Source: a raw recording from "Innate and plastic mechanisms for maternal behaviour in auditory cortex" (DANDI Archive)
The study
Pups away from the nest emit ultrasonic distress calls, and virgin females co-housed with a mother and litter can come to retrieve them. The authors imaged excitatory or inhibitory neurons in the auditory cortex of female mice during pure tones, pup calls and calls with altered timing, to ask how much of the cortex's sensitivity to pup calls is innate and how experience and oxytocin shape it.

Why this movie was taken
It is one of many recordings, made at stages from naive to after retrieval began. Mouse NV25 (C57BL/6), a co-housed virgin female, was imaged in vivo by two-photon microscopy 24 h after her first retrieval. One grey panel shows a calcium indicator (type not recorded) in inhibitory neurons; a cell brightens as calcium rises with firing. Pure tones in half-octave steps were played, but their times are not stored, so changes cannot be matched to tones. This is a 59 s excerpt (raw frames 229-462 of 1450, about 3.9 frames per s), smoothed with a 3-frame (0.8 s) running mean, at fixed contrast, without motion or bleaching correction. Scale and orientation are unknown.

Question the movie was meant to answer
Do inhibitory neurons in auditory cortex change their calcium signal while tones are played, and which cells, when and how strongly?

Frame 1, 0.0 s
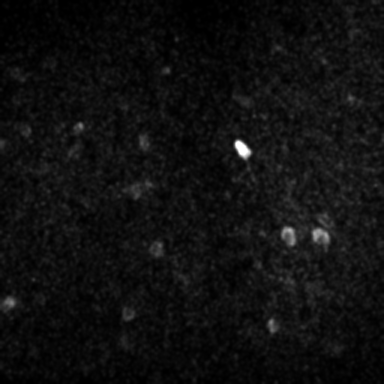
Inhibitory interneurons scattered through the auditory cortex of a living mouse are being filmed; they release GABA onto neighbouring neurons and, in other studies, shape the gain, timing and frequency tuning of sound responses. Tones reach them through thalamic and local excitatory input; spikes open voltage-gated calcium channels, and the indicator brightens, then decays more slowly than the spikes themselves. The experiment asks which of these cells tones recruit, a day after this female first retrieved a pup.

At this moment a dozen or so somata stand out sparsely from dark neuropil, as expected when only a minority class carries the indicator. Two neighbouring cells have bright cytoplasmic rims around dimmer centres, so the indicator is largely kept out of their nuclei, the usual sign of a healthy labelled neuron. One compact soma is far brighter, filled throughout, with a thin process leaving one end that seems to fork, probably a dendrite. It may be firing strongly, or it may simply hold much indicator or chronically high calcium; its signal is clipped here, so further rises would be hidden. Most other cells are faint, consistent with low calcium, low expression or lying partly out of focus. One frame gives no baseline, so only later changes can separate activity from expression.

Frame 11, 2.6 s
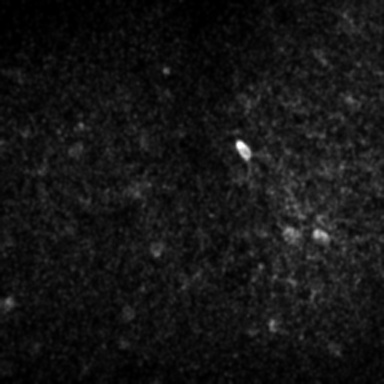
The brightest interneuron is probably clearing calcium after firing that began before the excerpt. Its soma loses about a third of its signal over the first 2.3 s while the two rimmed neighbours hold nearly constant, so a field-wide loss of light is unlikely. As it dims, a darker interior shows, probably the nucleus; its earlier "filled throughout" look was therefore at least partly clipping. A decline over seconds fits pumps and buffers lowering calcium and the indicator releasing it. A small soma near the tissue's lower margin brightens by over half at about 0.9 s and is back by 1.5 s, perhaps a brief burst of its own.

By 2.6 s the neuropil around and beyond these cells brightens, and the brightest soma turns upward with it, gaining about a third within a single frame interval, while the pair gains nothing. Shared excitation of this cell and of many fine interneuron dendrites and axons could do this, driven by a tone or by arousal. The pair's rims blur at 2.3 to 2.6 s, so the brain has also moved briefly, perhaps partly in depth, and some of the neuropil gain may come from a new focal plane.

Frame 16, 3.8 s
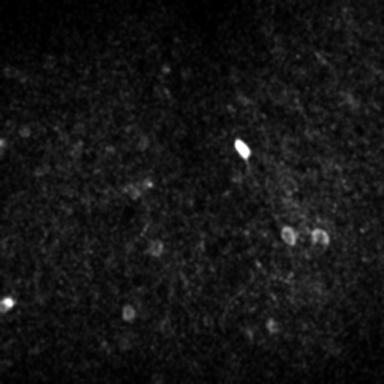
A brief, shared excitation probably swept through this inhibitory network, with at least three cells outlasting it. The neuropil signal peaks around 2.8 to 3.3 s and has largely faded by 3.8 s, while the brightest interneuron refills to clipping by 2.8 s and stays there. A soma at the tissue's far edge more than triples between 2.6 and 3.3 s and stays bright, and a second soma higher on that edge, cut by the field's border, more than doubles. Somatic calcium in all three probably rose with a burst of spikes and is slow to clear. A tone or arousal could drive this; neither can be assigned.

Movement explains less of this than it first seemed. The pair's rims are sharp again by 3.1 s, while the neuropil is at its peak, and most faint somata keep their own brightness and merely stand out less against brighter surroundings. A thin neurite with a bright spot comes and goes with the neuropil, probably through calcium entry, though a small focal shift is not excluded. One ringed soma opposite the pair climbs only as the neuropil fades, roughly doubling by 3.8 s, perhaps recruited late. The pair shows little clear recruitment.

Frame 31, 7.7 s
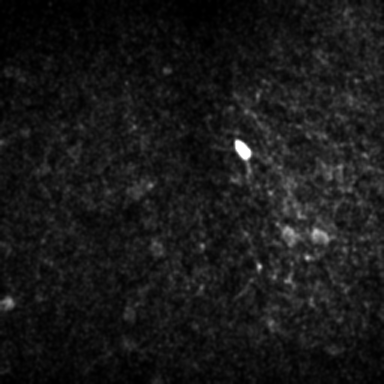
The inhibitory network falls quiet for about 3.5 s, then a second shared neuropil event begins. The brightest interneuron dims partly by 4.6 s, and the edge cell loses most of its gain by about 5.1 s, both consistent with calcium clearance after the first burst. Near the tissue's lower margin, a small soma brightens twice, near 4.6 and 6.4 s, then fades, possibly firing on its own schedule.

By 7.7 s, about 5 s after the first onset, fine processes around the brightest cell and rimmed pair light up abruptly; that cell and its dendrite brighten too, and the edge cell starts to climb, while the pair gains little. Recurrent excitation by a tone or arousal could do this. The pair's rims blur slightly, so the brain has probably moved a little again, perhaps with arousal or body movement. Yet most faint somata keep their brightness and only lose contrast against the brighter neuropil. That favours real calcium entry over a change of focal plane, without excluding a focal contribution.

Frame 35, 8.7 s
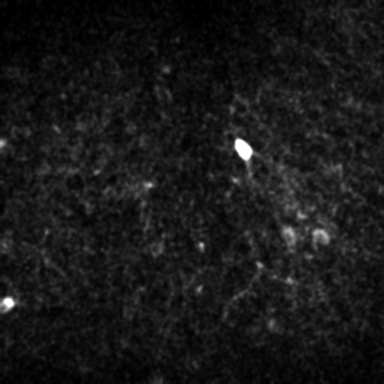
The second shared event runs its course in about a second and again leaves the edge interneuron with raised calcium. Neuropil on the side of the brightest cell and rimmed pair peaks around 7.9 to 8.2 s and is fading by 8.7 s. The edge cell nearly quadruples from its quiet level to a peak near 8.2 to 8.4 s and is still high, and the second soma higher on that edge triples beside it. This repeats the earlier order, neuropil first and soma outlasting it, so both edge cells were probably recruited twice, by brief synaptic drive followed by spiking with slow calcium clearance. The brightest cell stays clipped, hiding any further rise.

The pair's rims blur, then re-form as arcs without lasting gain, so these two cells again show little recruitment. Fine neurites, including a longer stretch of the spotted one, brighten with the neuropil and are slightly slower to fade, as expected if calcium entered them. The tissue shifts sideways by well under a tenth of a soma's width, which is too little to produce gains of this size in the edge cells, although some change in depth remains possible.

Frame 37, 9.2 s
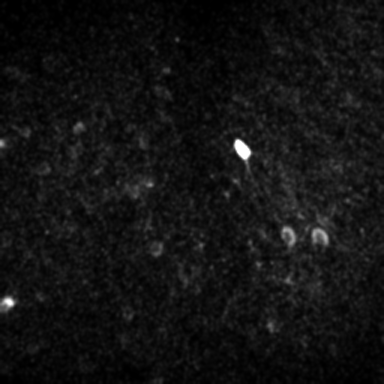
The two edge interneurons and the brightest cell still hold raised calcium as the shared event ends, and this is hard to blame on movement. The lower edge cell has lost about a third of its gain since its peak and the upper one about a quarter, while the brightest cell remains partly clipped. All three stay well above their quiet levels although the rimmed pair has sharpened into clean arcs, so residual calcium after spiking explains them better than focus does.

The neuropil and the spotted neurite dim over the same half second. Small dendrites and axons can clear calcium faster than somata because they have more membrane for their volume. Faint somata opposite the pair stand out again as the background darkens. One of them is also gaining brightness of its own, nearly doubling since 8.4 s, so it may be recruited late. The brightest cell's process now resolves as thin strands running toward the pair, probably dendritic branches. The pair's clearer rims need no new firing.

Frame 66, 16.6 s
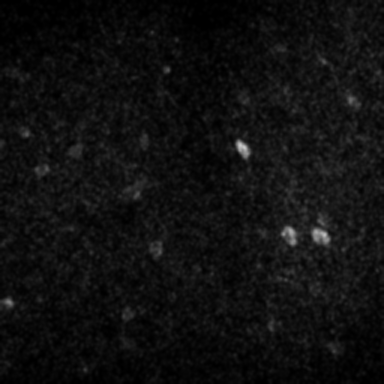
The inhibitory network settles into its longest quiet spell so far, and its active cells clear calcium at different rates. The neuropil has faded by 10.5 s, and no shared event is evident afterwards. The lower edge interneuron loses most of its signal by then, and the upper one is nearly gone by 11.8 s. The brightest interneuron declines steadily, its clipped core shrinking until it vanishes at about 13 to 14 s, and ends close to the rimmed pair. Much of its earlier brightness was therefore probably activity rather than heavy indicator loading alone. Its slower fall could reflect lingering spikes, stronger calcium buffering or a larger starting load hidden by clipping. Its dendrite fades early.

A small soma opposite the pair stays bright to about 10 s and fades by 11.5 s, outlasting the event like the other recruited cells. The pair holds nearly steady, so bleaching or field-wide light loss is unlikely, although their centres fill in, so slight depth drift may add to the dimming. A small soma near the lower margin brightens modestly around 11.8 to 12.8 s, then fades, possibly firing independently.

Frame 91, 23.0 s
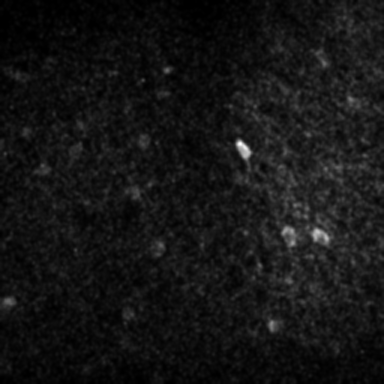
The inhibitory network shows a weak shared rise at about 18.3 s and then begins a third strong event near 22.8 s. The weak rise lasts about a second and reaches only a quarter to a third of the earlier neuropil events. With it, a compact spot beside the rimmed pair flares about fourfold and fades by 20 s, probably an active neurite, and one cell of the pair gains about a fifth and decays over some 2 s. The brightest interneuron gains little. The weak drive therefore seems to favour different cells, as a tone of another frequency might. Onsets are now spaced by close to 5, 10 and 5 s, a first hint of a regular drive.

The brightest cell reaches its lowest level so far around 20 s, then rises with its process by 23.0 s as neuropil around it and the pair brightens again. Shared synaptic drive probably reaches fine dendrites and the soma together. The pair's rims blur only slightly, and neither edge shows a clearly recruited soma yet.

A small soma near the lower margin brightens sharply by 21.0 s while the neuropil is quiet, dips, then brightens again near 22.3 s. That fits private bursts of spikes and calcium clearance, supporting independent firing.

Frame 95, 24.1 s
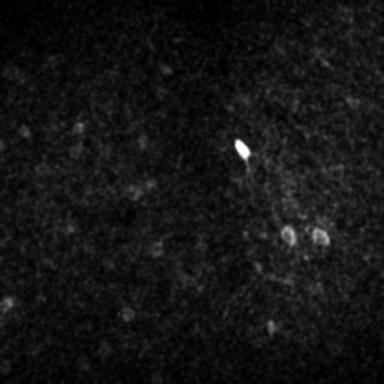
The third strong event peaks and fades within about a second, and the brightest interneuron again outlasts it. Its soma refills to clipping by 23.3 s and stays partly clipped at 24.1 s, after the surrounding neuropil, strongest around 23.3 to 23.6 s, has largely dimmed. This is the third such rise, so the cell is probably driven reliably by whatever strongly recruits the network, spiking and then clearing somatic calcium slowly.

The pair's rims open into arcs by 23.6 s and close by 24.1 s, so there is some brief movement. The curved, spotted neurite rises and falls with the neuropil, which fits calcium entering it, though a small focal change could help. The faint somata opposite mostly keep their brightness and only lose contrast while the neuropil is bright.

The lower edge interneuron rises only slightly, by about a sixth of its gain in the second event, and the upper one not at all, so their recruitment varies between events. The pair again gains little. A small soma opposite the pair nearly doubles by 24.1 s as the neuropil fades, as one did after the second event, so it may be recruited late. The small soma near the lower margin fades until about 23.8 s, probably still clearing calcium from its earlier bursts.

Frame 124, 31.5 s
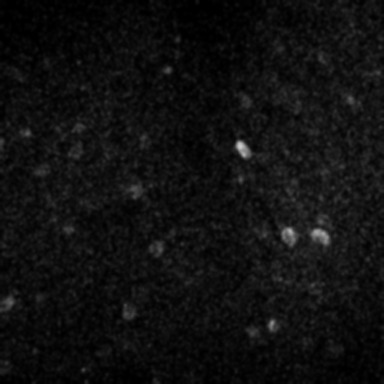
The inhibitory network quiets after the third strong event, then shows a second weak shared rise at about 28.4 s. The brightest interneuron falls below full clipping by 25.3 s and declines more slowly afterwards, with a small bump at 28 s before it ends close to the rimmed pair. The early drop probably marks the end of its burst, with pumps and buffers lowering calcium; the slow tail could reflect slow extrusion, indicator kinetics or a little continued firing.

The weak rise starts near 27.9 s, about 5 s after the third event began, and is about a quarter of that event's size. It recruits a different set of cells: the lower edge interneuron gains modestly, and three faint somata, two opposite the pair and one beside the lower-margin cell, at least double together by 28.4 to 28.7 s. The lower edge cell is back by 29.5 s, but the faint somata fade over several seconds. Such coincident, cell-specific gains while the pair holds steady fit shared drive better than focus, and would suit a tone of another frequency.

The lower-margin soma brightens near 24.9, 27.4 and 29.5 s, only partly related to the shared rise. The pair's rims vary, suggesting slight depth drift.

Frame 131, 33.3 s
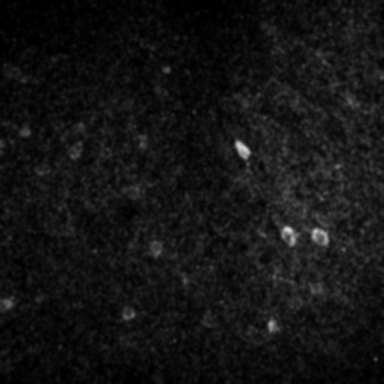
Another strong shared event is beginning, about 10 s after the third strong one and 5 s after the weak rise at 28 s. The neuropil around the brightest interneuron and the rimmed pair stays low until about 32.8 s, then rises by 33.3 s. The brightest cell brightens slightly and the base of its process reappears, consistent with synaptic drive letting calcium into fine dendrites and the soma together. No edge interneuron is clearly recruited yet.

The pair's filled centre and crescent turn into closed rims around dark nuclei, which suggests a slight shift in depth, but neither cell gains much, so it cannot account for the neuropil rise. The faint soma beside the lower-margin cell fades through this interval; it had brightened with the weak rise, so calcium clearance is a simpler reading than drift.

The lower-margin soma roughly doubles by 32.8 s, its highest level so far, while the neuropil is still low, then falls as the neuropil rises. That looks like another burst of its own, ahead of the shared drive.

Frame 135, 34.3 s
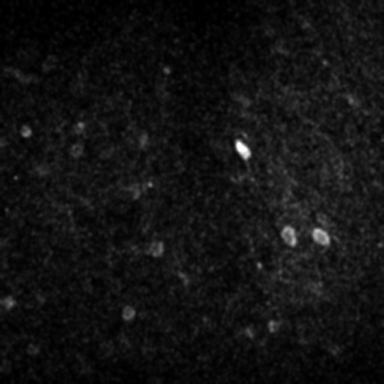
The fourth strong event is now confirmed, and it recruits the brightest interneuron as the previous three did, though more weakly. The neuropil around it peaks near 33.5 to 33.8 s and has mostly faded by 34.3 s, while its soma rises to partial clipping by 33.8 s and holds there. Brief synaptic drive probably triggered spikes whose somatic calcium clears more slowly than calcium in fine processes. Counting the two weak rises at 18 and 28 s, six onsets now fall close to multiples of 5 s, with one empty slot near 13 s. That suggests a regular drive, such as repeated sounds that excite these cells unequally.

One cell of the rimmed pair gains about a quarter by 33.8 s and is falling by 34.3 s. This is the same cell that responded to the weak rise at 18 s, so it may share drive with that event, although the neuropil over it adds to the signal. Two small somata opposite brighten by about half, one into a ring, and the lower-margin cell's companion doubles, again as it did at 28 s. Neither edge shows a clear response. The lower-margin soma dims throughout, suggesting calcium clearance after its earlier private burst.

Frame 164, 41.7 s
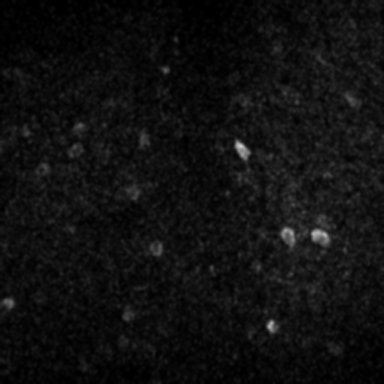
The inhibitory network quiets again, and the brightest interneuron clears most of the calcium from the fourth event quickly. Its soma drops from clipping to near the rimmed pair's level by 35.6 s, then plateaus, and its process fades. The rapid fall followed by a slow tail repeats the third event, so each burst is probably short, with residual calcium or sparse spiking sustaining the plateau. Neuropil stays low, and no fifth shared event is evident.

Activity during this lull is again local. The lower-margin soma is dim at 36.9 to 37.9 s, bright at 39.2 s, dimmer at 40.5 s and bright again at 41.7 s, suggesting two private bursts. A small soma on the opposite side also brightens at 39.2 s and fades by 40.5 s; shared input is possible, but one coincidence cannot show it.

The pair's centres fill and clear without lasting gain, so slight depth shifts continue and may exaggerate these small-cell changes.

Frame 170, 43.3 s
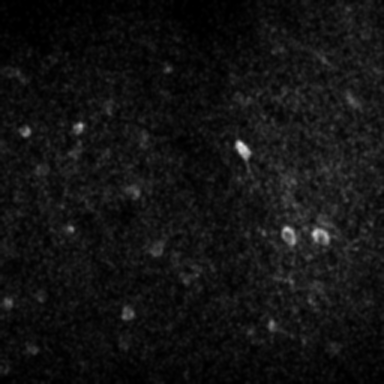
A fifth strong event is beginning, about 10 s after the fourth. The brightest interneuron brightens by 43.3 s as its process reappears, first as a stub at 43.0 s, and the neuropil between it and the rimmed pair rises slightly. Synaptic drive probably lets calcium into fine dendrites and soma together again. All onsets so far, weak ones included, are spaced by close to multiples of 5 s, which strengthens the case for a repeating stimulus, though tone times remain unknown.

Before that, four small somata on the side opposite the pair brighten together from about 42.3 s, roughly doubling or tripling to a peak near 43.0 s, with only a slight neuropil rise on that side. Three of them also rose with the weak event at 28 s, so they may form a group with shared input. The pair keeps its shape and brightness until 43.0 s, and not all neighbouring faint cells change, so selective firing explains this better than focus, which may still contribute. This rise comes about a second ahead of the 5 s rhythm, so it may be spontaneous or otherwise driven. The lower-margin soma dims from about 42.2 s, probably through calcium clearance.

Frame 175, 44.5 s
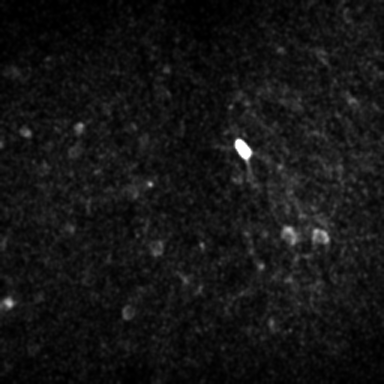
The fifth strong event is confirmed, and it recruits the brightest interneuron and, more slowly, the lower edge interneuron. The brightest soma reaches clipping by 43.5 s, the neuropil peaks around 43.8 to 44.0 s, and the edge cell roughly doubles by 44.3 s. Both somata stay bright at 44.5 s, when most neuropil signal has gone. The edge cell's gain is only about 40% of its gains in the first two events, and it responded slightly or not at all to the third and fourth, so its recruitment is graded and probably depends on the stimulus or network state.

The brightest cell's dendrite becomes traceable toward the rimmed pair, and a faint process appears at its other side, consistent with calcium entering its branches. The spotted neurite brightens with the neuropil, and the pair blurs slightly without lasting gain. The small somata opposite lose part of their earlier gain while the neuropil is bright, and some begin to recover by 44.5 s; their calcium may be clearing, or slight movement may dim them briefly. A compact spot on that side, still bright at the end, is probably an active neurite, though it could have shifted into focus.

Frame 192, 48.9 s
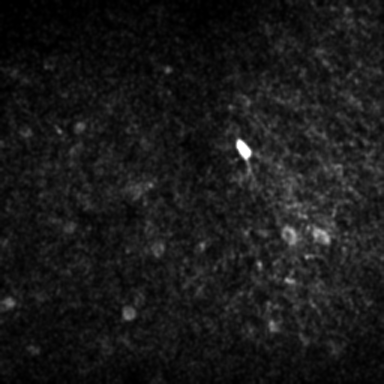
A sixth strong event is beginning, with its onset near 48.4 s, about 5.1 s after the fifth began. That further supports a repeating stimulus, though an internal rhythm is not excluded by this excerpt alone. Between 48.1 and 48.9 s the neuropil around the brightest interneuron and the rimmed pair rises strongly, and that cell returns to clipping as its process reappears. Faint somata opposite stay visible, so synaptic drive probably contributes much of the rise, although the pair's slightly blurred rims suggest some movement.

Before this, the brightest cell cleared calcium gradually, and the lower edge cell faded by about 46.1 s, as after earlier bursts; it is only starting to climb now. Around 48.1 s the lower-margin soma and a small soma on the opposite side are bright together while the neuropil is quiet, then ease. A similar coincidence occurred at 39.2 s, so the lower-margin cell's bursts may be less private than I suggested. A ringed soma opposite the pair then more than doubles to a peak at 48.6 s, just ahead of the neuropil peak, and is already declining by 48.9 s, so it was probably excited early in this event.

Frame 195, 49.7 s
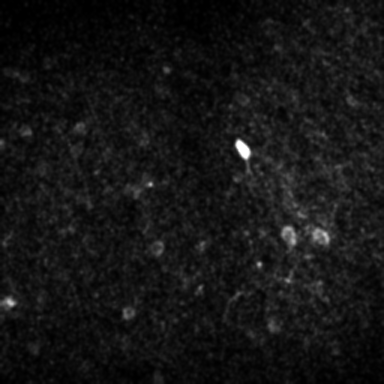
The sixth strong event is confirmed. It recruits the brightest interneuron for the sixth time and, with a delay, the lower edge interneuron. The neuropil is strongest at about 48.9 to 49.2 s and has largely faded by 49.7 s, while the brightest soma stays clipped and the edge soma roughly doubles through 49.4 s and remains bright. Brief dendritic drive followed by spiking, with slower somatic calcium clearance, again fits best. The edge cell has now clearly joined four of six strong events, the first two about two and a half times as strongly as the fifth and sixth, so its threshold or preferred input probably differs from the brightest cell's. The upper edge soma gains slightly at 49.2 to 49.7 s, far less than in the first two events.

The curved, spotted neurite brightens with the neuropil and a compact spot opposite the pair lights up, both probably active processes, while the tissue shifts by well under a tenth of a soma's width. The pair's rims sharpen with little gain. The ringed soma opposite and the lower-margin soma both fade, most simply through calcium clearance after their earlier rises.

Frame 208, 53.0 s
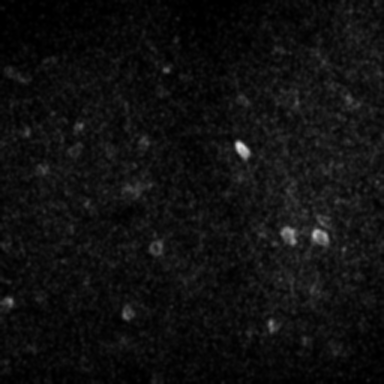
The inhibitory network quiets after the sixth event, and its recruited cells clear calcium at different rates. The neuropil and the brightest interneuron's dendrite are mostly faint by 50.2 s. Its soma stays near clipping until about then and declines gradually, still above the rimmed pair at 53.0 s. That is slower than after the third and fourth events, but similar to the decline after the fifth, which followed a 10 s gap. Leftover calcium from a recent burst therefore cannot be the whole reason; a stronger or longer burst, whose size clipping hides, would also prolong the tail. The lower edge interneuron dims by about 51 s but keeps a residual signal.

The small lower-margin soma roughly doubles by 52.0 s while the neuropil is quiet, then eases by 53.0 s, consistent with another local burst. The spotted neurite fades with the neuropil, and the pair's centres fill without clear gain, so slight depth drift may contribute to small changes such as a faint ring emerging beside one of the pair.

No seventh event has begun; a 5.1 s rhythm would predict one near 53.5 s, if every cycle succeeded.

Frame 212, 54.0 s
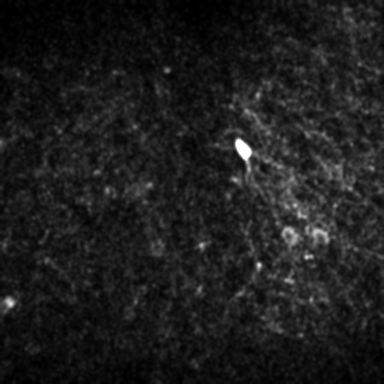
The inhibitory network enters a seventh strong event within the window a 5.1 s rhythm predicted. This strengthens the case for a repeating stimulus such as tones, with the weak and silent cycles perhaps being frequencies that drive these cells poorly. The brightest interneuron and nearby neuropil begin rising around 53.5 s; its soma is clipped by 53.8 s and the neuropil on the opposite side is still climbing at 54.0 s. Its dendrite becomes traceable toward the rimmed pair, consistent with calcium entering the branches during synaptic drive and spiking. The lower edge interneuron doubles from its residual level by 54.0 s, its fifth clear recruitment in seven strong events, and the upper edge soma starts to rise.

The spotted neurite brightens again, the pair's rims open into arcs, and the lower-margin soma and faint somata opposite are hard to pick out, largely because the neuropil around them is brighter. Small tissue movements accompany several events, so sounds may trigger small body movements, as pure tones do in other mice (PMC13326863), or movement and arousal may themselves excite the network. Refocusing may add a little to the neuropil gain.

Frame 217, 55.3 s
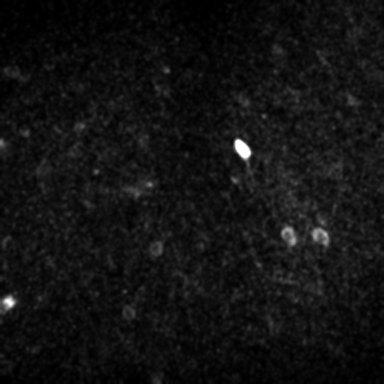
The seventh strong event runs its course, recruiting the brightest interneuron and both edge cells strongly. The neuropil is strongest at about 54.0 to 54.3 s and has largely faded by 55.3 s, while the brightest soma stays clipped. The lower edge soma keeps climbing to about 54.5 to 54.8 s, as high as in the second event, and is still bright at 55.3 s. The upper edge soma rises about sixfold to a peak at 54.5 s, its strongest response so far, and has lost more than half of that gain by 55.3 s. Brief synaptic drive followed by spiking, with slower calcium clearance in somata than in fine processes, still fits. Both edge cells respond best to the same events, so they may share a preferred input.

The brightest cell's dendrite is clearest at 54.3 to 54.5 s, when it can be followed to the rimmed pair, and shrinks to a faint stub by 55.3 s as calcium leaves it. The spotted neurite fades in step, and the pair's rims close without lasting gain. The somata remain raised after the pair's rims have closed, so their calcium gain is probably real rather than a focal effect.

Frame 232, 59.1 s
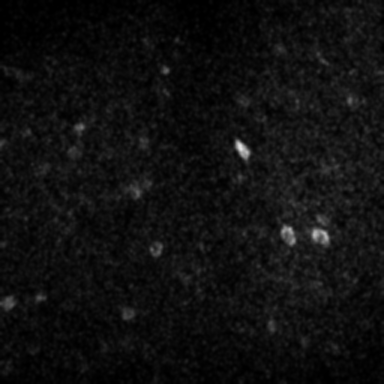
The inhibitory network is quiet again as the excerpt ends, and its recruited cells are clearing calcium from the seventh event. The brightest interneuron declines from about 55.3 s, its clipped core shrinking away by about 58.5 s, to slightly above the rimmed pair. The lower edge interneuron falls faster, keeping only a residue from about 57.3 s, while the upper one is faint by then. No eighth strong event appears by 59.1 s. A 5.1 s rhythm predicts an onset near 58.6 s and a peak just after the excerpt ends, so this is probably a silent cycle, but the test is incomplete.

Near 57.5 s the lower-margin soma and a small soma opposite brighten together, as at 39.2 and 48.1 s, so occasional shared input is more plausible now. A faint neuropil rise and two more small somata opposite follow at about 58 s, ahead of the rhythm. The pair's centres fill and a faint neighbouring ring appears, so refocusing may contribute.

Overall, the brightest cell joined all seven strong events, the lower edge cell five clearly, and the pair little, apart from one member's modest gains near 18 and 34 s. Tones may drive this selectivity, but sound-triggered movement and arousal remain alternatives.

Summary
Inhibitory interneurons in auditory cortex receive thalamic and local excitation; their spikes admit calcium, and the GABA they release restrains neighbouring neurons. Here the labelled network alternated between quiet spells and seven strong shared events, beginning near 2.6, 7.4, 22.8, 33.3, 43.3, 48.4 and 53.5 s, plus two weak ones near 17.9 and 27.9 s. In each, neuropil calcium rose and fell with a half-width of about 1 s, probably reflecting synaptic drive to fine processes. The brightest interneuron rose in every strong event and outlasted the neuropil, as expected if it spiked and its soma cleared calcium slowly. A lower edge interneuron responded strongly in the first, second and seventh events, about 40% as much in the fifth and sixth, and barely in the third and fourth. An upper edge cell joined the first, second and, most strongly, the seventh. The weak events favoured other cells: a neurite and one cell of the rimmed pair at 18 s, several faint somata at 28 s. A small lower-margin cell brightened mostly between events (for example 21.0, 32.8 and 48.1 s). Brief movement accompanied several events, but sideways shifts stayed well below a tenth of a soma's width and most faint somata kept their brightness, so focus probably adds only a minor part.

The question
Partly. Inhibitory neurons do change their calcium signal during the tone session, but unevenly. The brightest interneuron is clipped at 9.2 and 48.9 s, yet below clipping at 33.3 and 59.1 s; clipping hides its peak, so its response strength cannot be measured. The lower edge cell rises about fourfold in its strongest events and twofold in others, and is dim at 33.3 and 59.1 s. The rimmed pair stays similar in most events; one of the two gains about a fifth to a quarter near 18 and 34 s. The events are probably locked to the sound playback: they keep a 5.1 s rhythm to within about 0.2 s, another tone recording from this mouse has its shared rises at the same phase of that cycle, and a pup-call recording of this field does not follow it. Which tone drove which event is unanswered, because tone times and frequencies are missing, and sound-triggered movement or arousal could contribute.

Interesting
1. All nine event peaks fall on a 5.1 s grid, with empty slots near 13 and 39 s, and the size and the cells recruited vary from slot to slot. Regular tones of changing frequency, some poorly suited to these cells, would explain this. Confidence that the timing is stimulus-locked is fairly high, because the phase recurs in another tone recording; that frequency sets the pattern is a guess. Recovered tone frequencies, or sorting all 1,450 frames by slot, would test it.

2. Small tissue movements accompany several events. In other mice, pure tones trigger whisking with subtle body twitches (PMC13326863), so sound may move the animal as well as excite the cortex. The association is moderately sure, its cause unknown. Face and body video, with motion-corrected imaging and a calcium-insensitive reference dye, would separate these.

3. Some small cells follow another schedule. The lower-margin cell brightens while neuropil is quiet, three times together with a small soma opposite (39.2, 48.1 and about 57.5 s), and several faint somata rise together near 28.4 and 43.0 s. They may belong to a different inhibitory subtype or share separate input. Confidence is low, since slight refocusing could mimic part of this. Subtype labelling and correlation analysis across the whole recording would test it.

